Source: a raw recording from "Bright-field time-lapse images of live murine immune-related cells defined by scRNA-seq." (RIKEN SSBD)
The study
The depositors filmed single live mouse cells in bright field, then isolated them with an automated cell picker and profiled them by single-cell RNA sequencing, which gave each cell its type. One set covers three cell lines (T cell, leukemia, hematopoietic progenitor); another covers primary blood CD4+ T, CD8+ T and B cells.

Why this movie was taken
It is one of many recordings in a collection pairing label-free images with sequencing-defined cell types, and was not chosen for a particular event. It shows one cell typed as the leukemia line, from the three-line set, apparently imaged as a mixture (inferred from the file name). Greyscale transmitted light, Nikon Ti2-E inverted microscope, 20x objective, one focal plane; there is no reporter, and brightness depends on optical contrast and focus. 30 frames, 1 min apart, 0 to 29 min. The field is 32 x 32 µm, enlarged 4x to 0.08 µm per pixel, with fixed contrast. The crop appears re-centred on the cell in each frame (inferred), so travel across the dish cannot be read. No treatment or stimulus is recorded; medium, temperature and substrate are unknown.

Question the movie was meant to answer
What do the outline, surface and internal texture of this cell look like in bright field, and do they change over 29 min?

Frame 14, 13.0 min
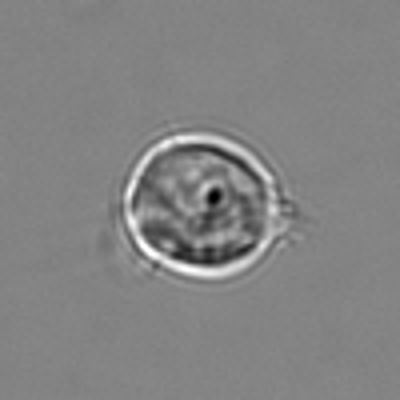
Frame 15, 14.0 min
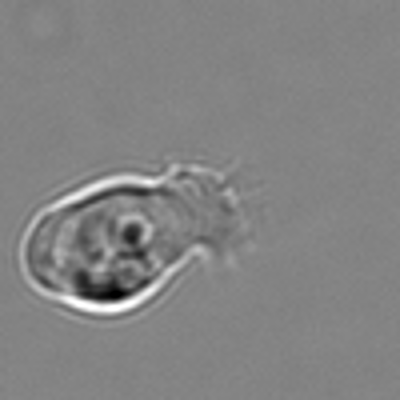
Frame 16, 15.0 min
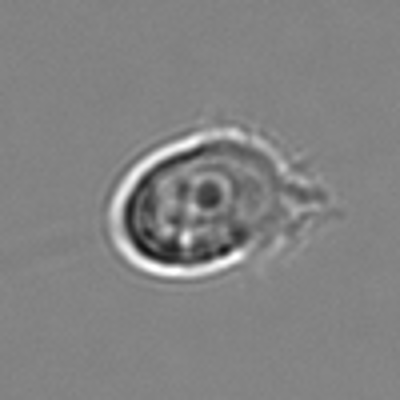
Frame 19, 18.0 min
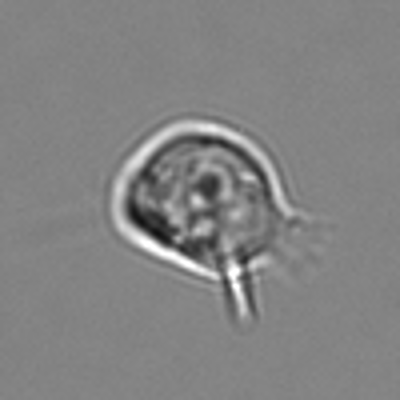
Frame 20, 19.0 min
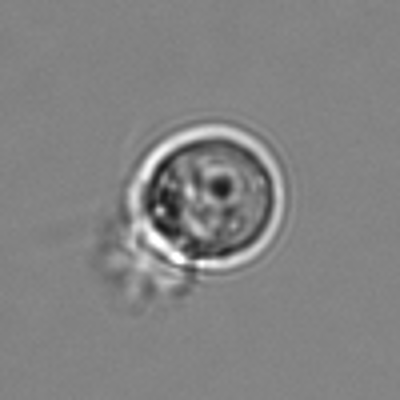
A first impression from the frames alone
Travel reverses without the internal axis reversing. Seen: while the body moves toward the strand, granules mostly remain in the strand-side half, the cytoplasm opposite stays finer, and most ruffles and points still form on the side being left. The 19 min fringe is an exception. The same layout carries the cell forward again from 22 min. Known: a leukocyte that turns by crawling usually either makes a U-turn or exchanges front and rear. Inference: the cell keeps its front-rear identity while being displaced rear-first, so movement and polarity are uncoupled.

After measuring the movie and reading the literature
Tethered leukemia cell backs up without turning round
In one movie, a leukemia cell trailing a thin strand crawled about 30 µm, then moved about 19 µm back toward the strand while, judged by eye, it still ruffled mostly at its old front in 13 of 15 frames; whether its inner layout stayed in place, and whether the strand pulled it, are not established.

What is missing comes first. No label or view of the strand's attachment exists, so tension, anchoring and the identity of front and rear cannot be tested. The automated tests of protrusion side failed their controls or were inconclusive, and granule asymmetry during the return did not, on average, exceed that in round cells. The report concerns one cell and one reversal.

The travel is measured. Background texture gave a consistent track: 29.6 µm forward in seven minutes, 19.2 µm back over fourteen with 11 of 14 steps backward, then forward again. Two round cells moved at most 0.9 and 1.9 µm per step. The return starts at 7 min, earlier than reported.

A thin strand trails from the left pole, mostly straight. Lines from 24 frames meet near where the cell began. This suggests a fixed attachment outside the crop. The return was slow and stepwise, without a clear elastic form.

By eye, unblinded, the main protrusion lay on the old front in 13 of 15 frames from 8 to 22. Frames 12 and 20 are exceptions, and 14 and 15 also show strand-side structures. A radial score agreed in 12 of 14 frames, but a version of it scored the same side in every frame of both round controls. A symmetric version gave 6 right and 7 left; a fine-texture version gave 7 of 14 and failed even in forward travel.

Granule texture was strand-heavy in 12 of 14 frames, with similar means for 14 back and 14 forward steps. Round cells gave the same sign and similar size. Frames 16 and 17 stand out; frame 13 reverses and 14 is neutral. Around 11-13 min the cell rounded and its dark body moved right, so a fixed internal axis is not shown.

Could excerpting produce this? Re-centred crops hide travel, so it is reconstructed; a camera-fixed background would not reveal stage drift. Debris agrees in frames 4, 5 and 14 but not 15. There is no projection or averaging. One focal plane and 1 min sampling could miss strand-side protrusions or a short exchange of ends. Enlargement cannot create a 19 µm return.

A tethered, still polarised cell carried backward is my preferred account (45%); transient depolarisation with backward crawling is close (30%). None of five other movies shows a clear repeat, and only one other moving cell was testable. Nearest opened paper is PMC8595366 on resistant rears; tethered uropods are also known. What remains new is this single measured return with ruffles mostly at the old front.

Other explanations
1) Brief loss of polarity, then active or mixed backward crawling, then re-polarising (30%). For: rounding at 11-13 min, texture reversal in frame 13, strand-side blade in 12, leading smooth lobe in 15, fringe in 20; symmetric score 6 right, 7 left. Against: ruffles on the old front in frames 14-19 by eye while moving back.
2) Drift or flow of a loosely attached cell (10%). For: debris mismatch in frame 15. Against: strand lies on the side toward which the cell moves, and its lines converge.
3) Real front-rear exchange (10%): not excluded without labels; disfavoured by ruffle side.
4) Tracking or centroid error, or other (5%). Against: crop motion alone shows it, and 19 µm exceeds body length.
Measurement caveat, not exclusive: the stable granule index is at least partly an offset of the metric or optics, as round controls have the same sign.

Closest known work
Nearest: PMC8595366 (passages opened): rear of strongly polarised HL60 cells resists signals to reverse. Same: persistent front-rear polarity. Different: optogenetic stimulus in channels; no tether or rear-first displacement in the passages read.
PMC10553818 (passages opened): back-stimulated HL-60 cells make U-turns or depolarise. Same: insensitive backs. Different: they turn.
PMC13694715 (passages opened): elongated tethered uropods and faulty detachment. Same: rear tether. Different: vessel wall in vivo; no return travel with retained front in the passages read.
PMC8184920 (passages opened): lysosomes at the uropod of motile dendritic cells. Same: rear granules. Different: no reversal.
Seen only as search openings: PMC4262208, PMC3808352, PMC10431918.
Left as new: one measured 19 µm return toward a trailing strand with ruffles mostly staying at the old front.

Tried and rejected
Thresholded protrusion score: dominated by strand and halo. Radial-excess score: biased right in round controls. Revised symmetric score: 6 right, 7 left in the back phase, 4 to 2 and 7 to 2 in the forward phases; also discards the pole itself. Fine-texture score: failed its forward positive case. Granule index and blob count: back phase not above round controls. Step-by-step correlation of velocity with granule index (-0.03) and protrusion excess (-0.07): no relation, which fits the claim but has little power. Automatic dark-spot tracking switched objects. Elastic fit not decisive. Registration of two other movies failed.

